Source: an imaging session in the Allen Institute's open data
# When the picture stays and the eye moves: change signals deep in mouse visual cortex

A mouse that must report when a picture changes has a problem the task was not built to pose. Its own eyes keep moving, so an unchanged picture keeps landing on different parts of the retina. The mouse described here made about 1,400 quick eye movements, or saccades, in one hour of work. Among picture-driven cells in its primary visual cortex, where the eye pointed predicted responses better than running, pupil size and licking together. A glance away from the usual direction made the local circuit answer an old picture partly as though it were new. Yet the mouse treated these false signals differently from real changes.

The same patch of cortex showed two other things. Many cells that ignored the long-practised pictures answered a film precisely. And a small group fired mainly once a picture had gone, leaving a brief trace of which one it had been.

## The circuit and the task

Signals from the eye reach primary visual cortex through the thalamus and arrive most densely in layer 4. Just beneath lies layer 5, whose large pyramidal cells send the cortex's output to other areas and to the brainstem. This recording followed 186 excitatory neurons at 375 µm below the surface, probably near the meeting of the two layers, in one seven-month-old male mouse.

The neurons made GCaMP6f, a protein that brightens when firing lets calcium in. A "transient" here means a brief brightening of a cell body by at least 12%. Such imaging misses most isolated spikes (Huang and colleagues, eLife, 2021), so a quiet cell need not be a silent one. Between the cell bodies lies the neuropil, a felt of axons and dendrites whose glow pools the activity of many neurons. It brightened 50 to 80 ms after each picture appeared. Its glow is treated here as a separate signal and excluded, as far as possible, from the figures for cell bodies.

One of eight photographs flashed for a quarter of a second, followed by half a second of grey. It repeated until another replaced it, and a lick at that moment earned water. About one flash in 25 was omitted. Five minutes of grey screen came before and after the task, and ten showings of a 30-second film ended the session.

The mouse had seen these pictures in 25 earlier sessions. It ran for 84% of the task and caught 105 of 132 scored changes. It was also impatient, starting to lick on 21% of ordinary repeats. Early licks postponed the next change, so a picture typically lasted 25 flashes, and one lasted 177.

## Few cells carry the familiar pictures

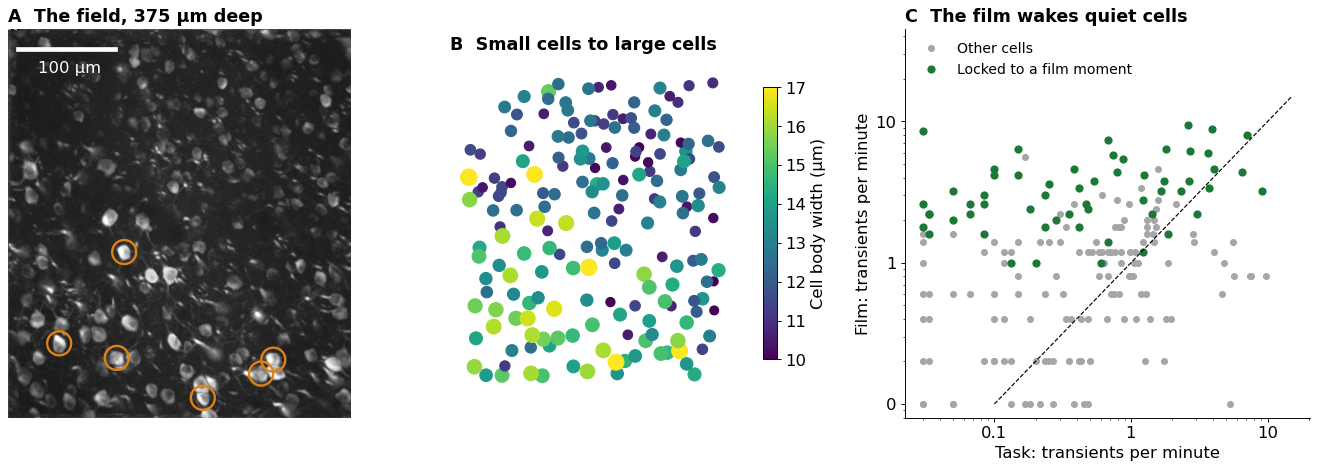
*The field (A, with the six cells richest in giant transients ringed), the gradient of cell size across it (B), and each cell's activity in the task and the film (C).*

An ordinary repeat set off transients in an average of 1.6 of the 186 cells. Only 27 cells, or 15%, reliably brightened by more than 2% on average to some picture, and 21 of those did so for just one. A bar of 1% admitted 48 cells. Even so, the population's response to a single flash identified the picture 77% of the time, where guessing gives 12.5%.

Preferences mostly held through the hour. Twenty of the 27 cells had the same favourite in both halves, and the typical cell's profile across the eight pictures correlated at 0.91 between halves. The patterns of the first half still identified 72% of flashes in the second.

Many quiet cells were nevertheless visual. During the five minutes of film, 141 cells produced at least three transients, against 64 to 101 in any five-minute block of the task. Fifty-seven fired at the same moment of the film on at least four of ten showings, where chance would give about four such cells. Thirty of the 57 had fired less than once every two minutes during the task, about a third of all cells that quiet. A cell's activity in the task said little about its activity in the film, with a rank correlation of 0.24.

The simplest explanation is narrow selectivity: eight still pictures miss most cells' preferred features, whereas a film offers many more, and motion too. Weeks of exposure may also have weakened responses to the pictures. This session cannot separate the two, and the mouse's pupil was wider during the film as well.

## Large cells at one end, and six with giant transients

Cell bodies grew across the field, from a median width of 12.1 µm in the third at one end to 14.6 µm in the third at the other. The plane probably slants from lower layer 4 into upper layer 5, though no anatomical marker confirms this. During the task, the median cell at the large end fired 0.87 transients a minute, against 0.32 at the small end. The large-cell third identified the picture on 61% of flashes and the small-cell third on 38%. Some of that gap may reflect how readily each cell type turns spikes into light.

Six cells, all at the large end, produced half of the session's giant transients, those that more than doubled a cell's brightness (335 of 676). These events lasted about half a second and came roughly every 80 seconds in each cell during the task. They were not tied to licks or changes. They were a third as frequent on the grey screen beforehand, and twice as frequent afterwards. Layer 5 pyramidal cells are known to fire bursts when input to the cell body coincides with input to their distant dendritic tufts (Shai and colleagues, PLoS Computational Biology, 2015). That these giants are such bursts is a guess.

Position did not organise picture preference. Cells 20 to 50 µm apart had barely more similar preferences than cells over 200 µm apart, with correlations of 0.06 and 0.02, and there was no reliable trend with distance.

## A change is loud in the neuropil, whether or not the mouse reports it

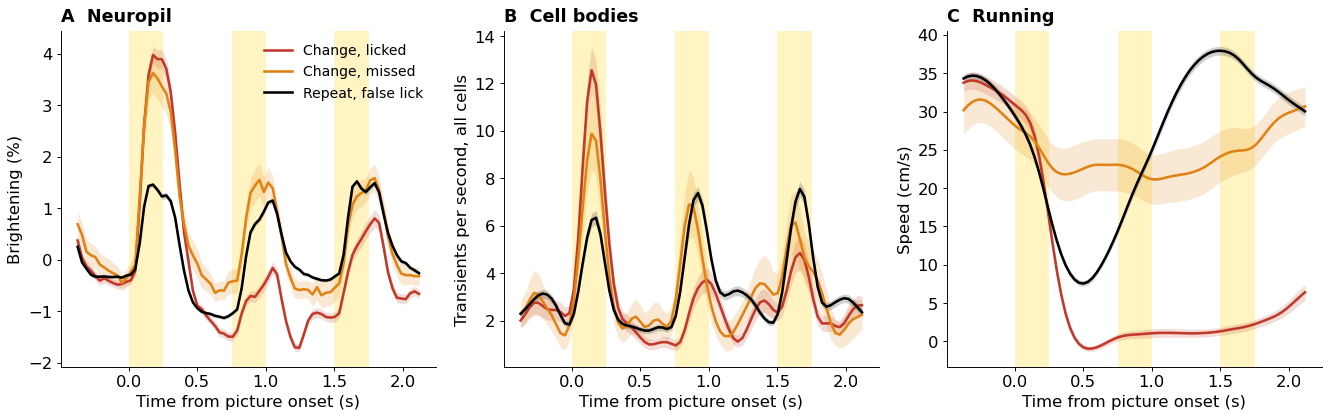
*Activity and running around caught changes, missed changes and false licks. Yellow bands mark pictures, and shading around lines shows standard errors.*

A picture that had just replaced another drove the neuropil 2.4 times as strongly as the same picture did as an ordinary repeat (95% interval 2.2 to 2.5). Every picture showed at least a doubling. The boost was present within 150 ms, well ahead of the typical lick at 350 ms, and it remained when the eye was steady.

Cell bodies were more restrained. They produced 1.6 times as many transients as on ordinary repeats, and only 1.25 times as many as on the flash immediately before the change. Of the 27 picture-driven cells, eight more than doubled their response, while seven responded less to a change than to a repeat. The strong pooled signal may therefore come from incoming axons, from dendrites, or from weak, shared firing that cannot be told from the neuropil's glow.

The boost followed the screen much more than the decision. It was 2.4-fold for changes that drew a lick and 2.2-fold for those that did not. Repeats that drew a false lick produced no boost at all (0.95), although the mouse braked for them almost as sharply at first.

The boost did not detectably depend on which picture had come before or how long that picture had lasted. Most of it was gone by the next flash, and the remainder faded over roughly a dozen more. After a reward, when the mouse stood drinking, the next neuropil response fell to 0.56 of normal. After an unrewarded change it was 1.2, so that deep dip probably belongs to stopping and drinking.

The likely mechanism for the boost is adaptation. Recently used synapses weaken, and a different picture arrives through rested ones. A model built on this principle reproduces both neural responses and mouse errors in this task (Hu and colleagues, PLoS Computational Biology, 2021). As it predicts, the flash after an omission drew a neuropil response 26% larger here, and false licks rose from 21% to 35%. The count of transients in cell bodies did not clearly rise.

## A cell's response depends on where the eye points

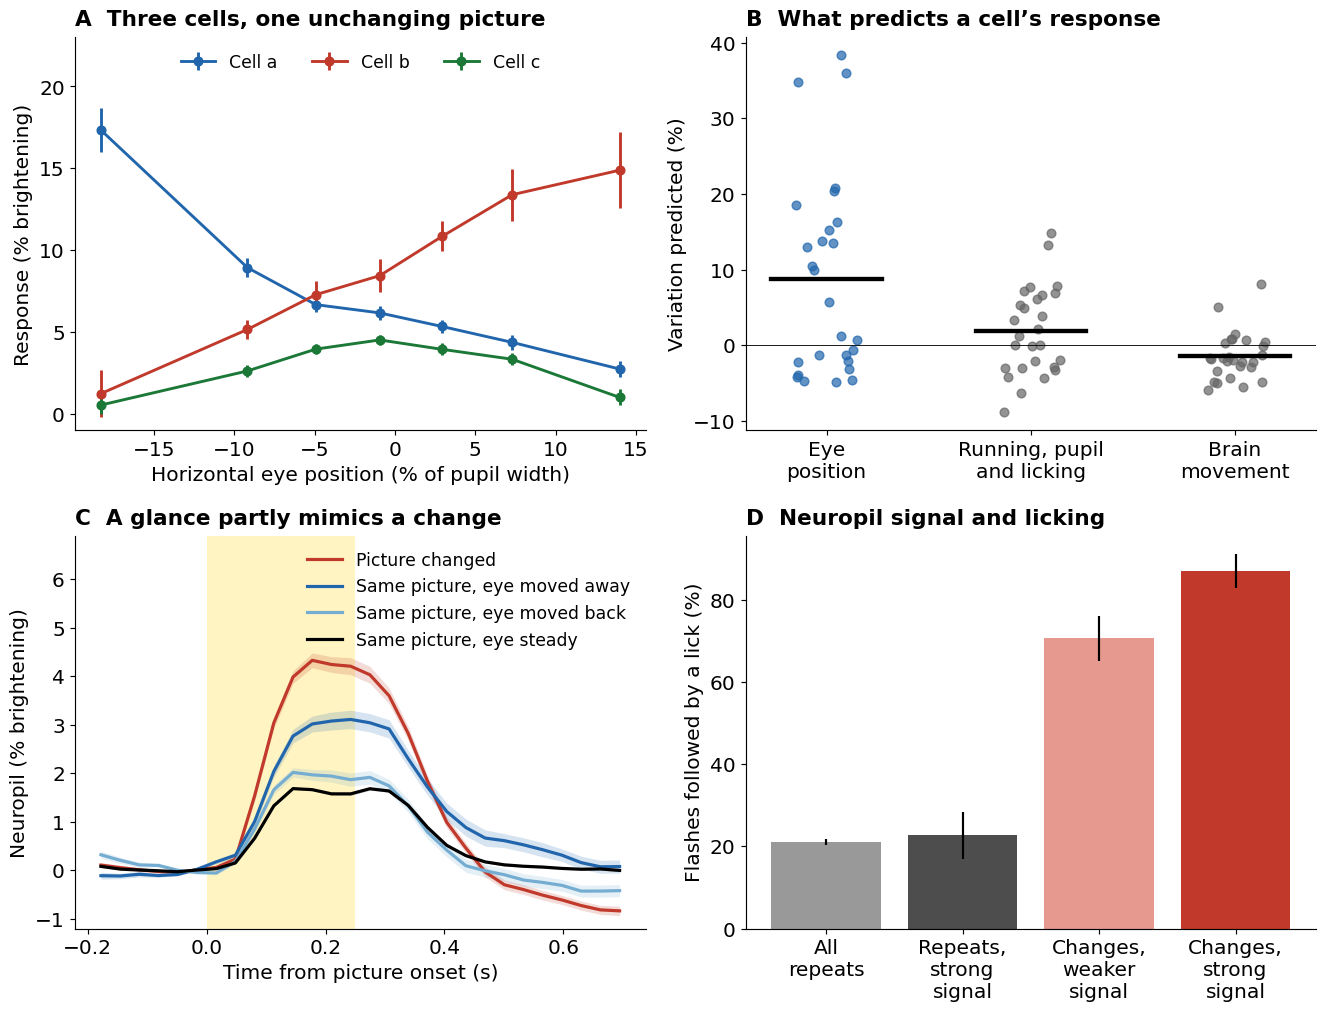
*Three cells that prefer the same picture, at different eye positions (A). Response variation predicted in each of the 27 picture-driven cells, with means as bars (B). Neuropil responses after large gaze shifts (C), and licking sorted by the strength of the neuropil signal (D).*

The picture-driven cells were unreliable: the typical one gave a clear transient on only a tenth of the flashes of its favourite. Part of this apparent noise followed the eye. In 18 of the 27, the response depended on the eye's horizontal position, even after allowing for running, pupil size, licking, brain movement and time in the session. These cells brightened by a median of 8.1% when the eye was in the quarter of positions on their good side, and by 2.3% in the opposite quarter. All 18 favoured the same side in both halves of the session.

Eye position predicted an average of 9% of the flash-to-flash variation in the 27 cells, judged on separate trials. In 13 of them it predicted between 10% and 38%. Running, pupil size and licking together predicted 2%, and movement of the brain under the microscope predicted nothing. This mouse ran nearly all the time, so the comparison leaves out much of the usual contrast between rest and running.

A general shift in arousal would push cells the same way. Instead, the cells divided about evenly between the two sides, and cells that shared a favourite picture could have opposite slopes. The dependence nearly vanished for pictures a cell did not prefer. The probable mechanism is geometric. Each cell watches a small patch of retina, and a slight turn of the eye slides an edge or texture into or out of that patch. If so, a stable preference for a picture is really a preference for a piece of it, seen from the mouse's habitual direction of gaze.

## A glance partly imitates a change

If adaptation is tied to places on the retina, moving the eye should bring an old picture onto rested pathways. On 87 repeats, the eye had moved since the previous flash by at least a sixth of the pupil's width, ending farther from its usual position. The neuropil response was then 1.7 times normal (interval 1.5 to 1.8), about half of the boost given by a real change. Cell bodies produced 1.5 times their usual transients, nearly as many as for a real change.

Large movements back towards the usual position, on 98 repeats, gave a neuropil response of only 1.1 times normal, though transients still rose 1.3-fold. The circuit may remain adapted to the view it has seen most, but an off-centre eye also sees different parts of the picture. Large gaze shifts preceded 6% of all repeats, but 34% of the repeats whose neuropil response exceeded that of the median real change.

The movement itself probably contributes. Mouse visual cortex receives a non-visual saccade signal from the pulvinar, a higher thalamic nucleus (Miura and Scanziani, Nature, 2022). Here, large saccades on a blank screen brightened the neuropil by 0.4%, compared with 1.6% for an ordinary picture. However, outward shifts that came at least 0.2 s before the flash still gave a 1.4-fold response, and allowing for running and brain movement left the effect intact. Fresh retinal input and a saccade signal probably both play a part.

Overall, licks followed 20% of large gaze shifts, no more than usual, and outward shifts were not reliably different. But licks followed nearly half of the shifts towards one side and only a tenth towards the other. Saccades of the first kind clustered a quarter of a second before licks, so they may be part of the response rather than its cause.

The 53 repeats with a neuropil response stronger than the median change drew licks 23% of the time. Changes came only after a pause in licking, and strong repeats after a similar pause drew licks on 7 of 18 occasions. Yet the weaker half of the real changes, with smaller responses than any of those repeats, drew licks 71% of the time. The stronger half drew 87%, though caught and missed changes did not reliably differ in strength.

The amount of activity in this patch therefore cannot by itself be what triggers a lick. The brain may pool over much more of the picture, read which cells are active, or discount activity that follows its own eye movements. These are guesses that one small field cannot decide among.

## Some cells report the picture after it has gone

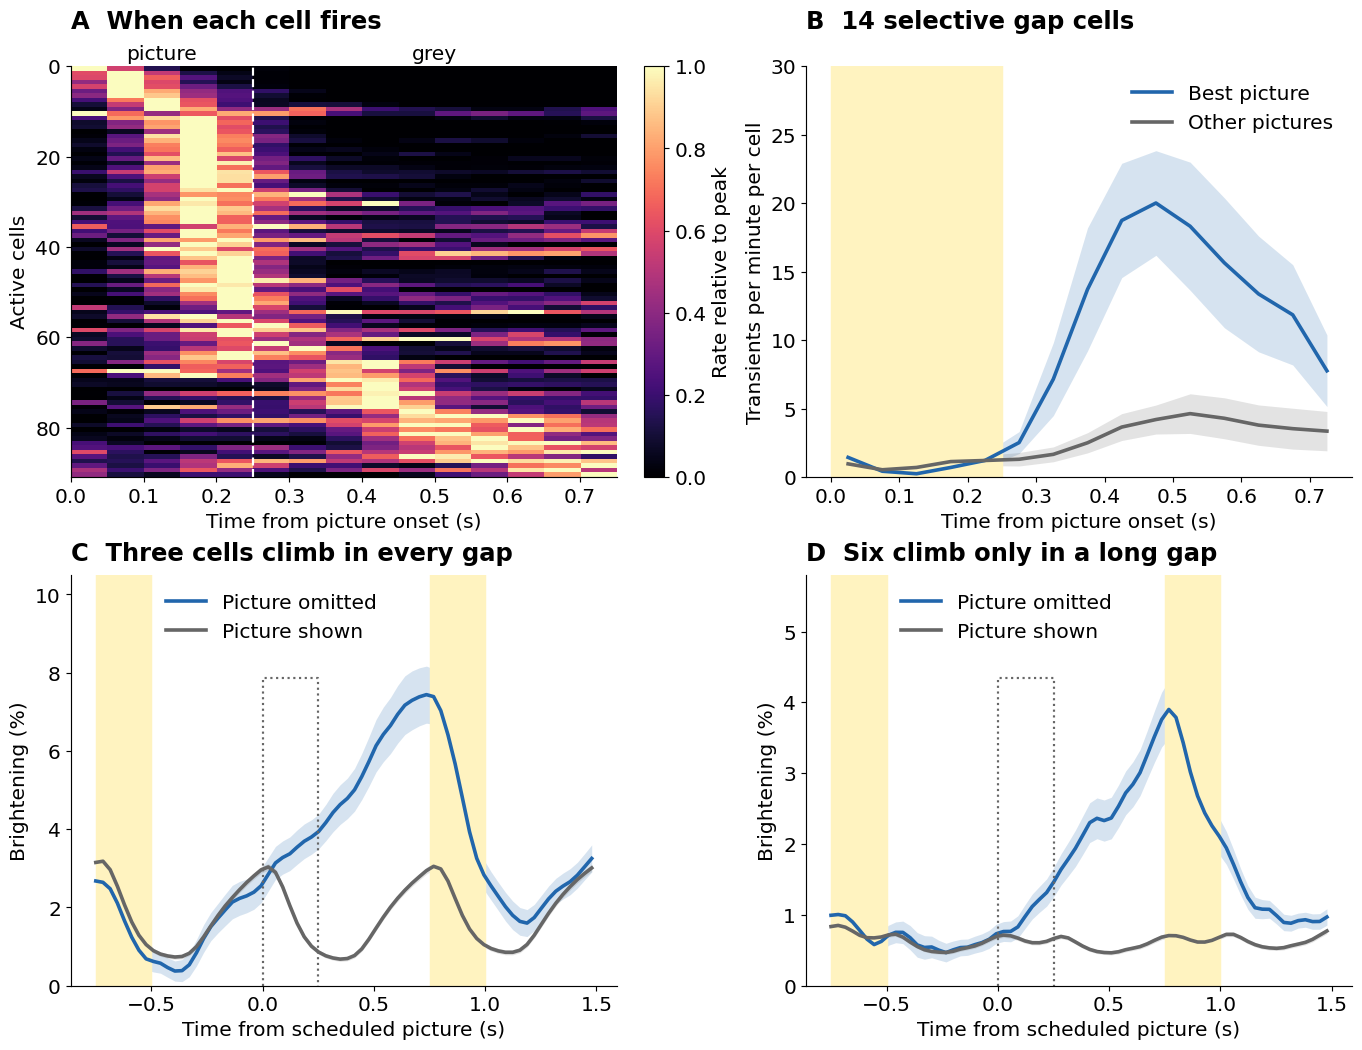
*Firing across the picture and the grey gap, with cells ordered by their timing on separate flashes (A). Gap cells after their best picture, chosen on separate trials, and after the others (B). Cells that climb when a picture (dotted box) is omitted (C, D).*

A third of the transients during the flash sequence began in the grey gap, at least 100 ms after the picture had vanished. These were new events, not the fading tails of earlier ones. Among 91 cells active enough to judge, 57 favoured the picture period and 17 favoured the gap. A cell's timing was very stable, correlating at 0.87 between halves of the session.

Fourteen of the 17 gap cells cared which picture had just been shown. They stayed nearly silent while it was on, then peaked about a quarter of a second after it disappeared. They fired in 9.6% of gaps after their best picture and 2.5% after the others. The contrast was the same when the mouse was running and not licking, and gap firing continued without saccades. Transients beginning in the gap, across all cells, identified the preceding picture 29% of the time, compared with 61% for transients beginning during the picture.

This might look like the memory the task requires, but it was short-lived. When the next flash was omitted, these cells fired in only 3 to 5% of the following gaps, with no clear picture preference. Identification from the whole population fell to 19%, a little above chance. The cells therefore seem to echo the picture just seen. A rebound from picture-specific inhibition, or a delayed response to the picture's disappearance, would produce this. Nothing here shows that the mouse uses the echo.

## An omitted picture lets a few cells climb

The population as a whole fired less when a flash was omitted, but nine cells became clearly more active. Their rate rose from 2.7 transients a minute during ordinary cycles to 9.6 during omissions. None fired on more than about a quarter of omissions.

Three were gap cells, probably inhibited by pictures: they fired 10 transients a minute in normal gaps and only 1.4 during pictures. When the picture failed to come, their climb simply continued until the next picture ended it, which needs no signal of surprise. Electrical recordings in this task show similar uninterrupted ramps in visual cortex (Nitzan and Buzsáki, Science Advances, 2025).

The other six showed little or no rise in normal gaps. They climbed only after the picture was due, from 0.9 transients a minute to 6. They could be slower versions of the same ramp, or could respond to the missing picture.

Both groups fired about twice as often during omissions as on the long grey screens, where the nine averaged 4 to 5 transients a minute. Simple release from inhibition therefore seems to fall short. A rebound, or some drive that builds while the mouse waits, may supply the rest.

## What this suggests about the circuit

In this one session, a deep patch of primary visual cortex behaved like a circuit that compares each retinal image with the recent past. Repeated input drove few cells, fresh input drove more, and the end of a picture released another set. The comparison responded both to a new picture and, in part, to a new view of the old one. The neuropil's strength told those two events apart about as well as the mouse did (76% against 78% correct), but they erred on largely different flashes. Deciding that the world has changed probably draws on more than this patch's summed response.

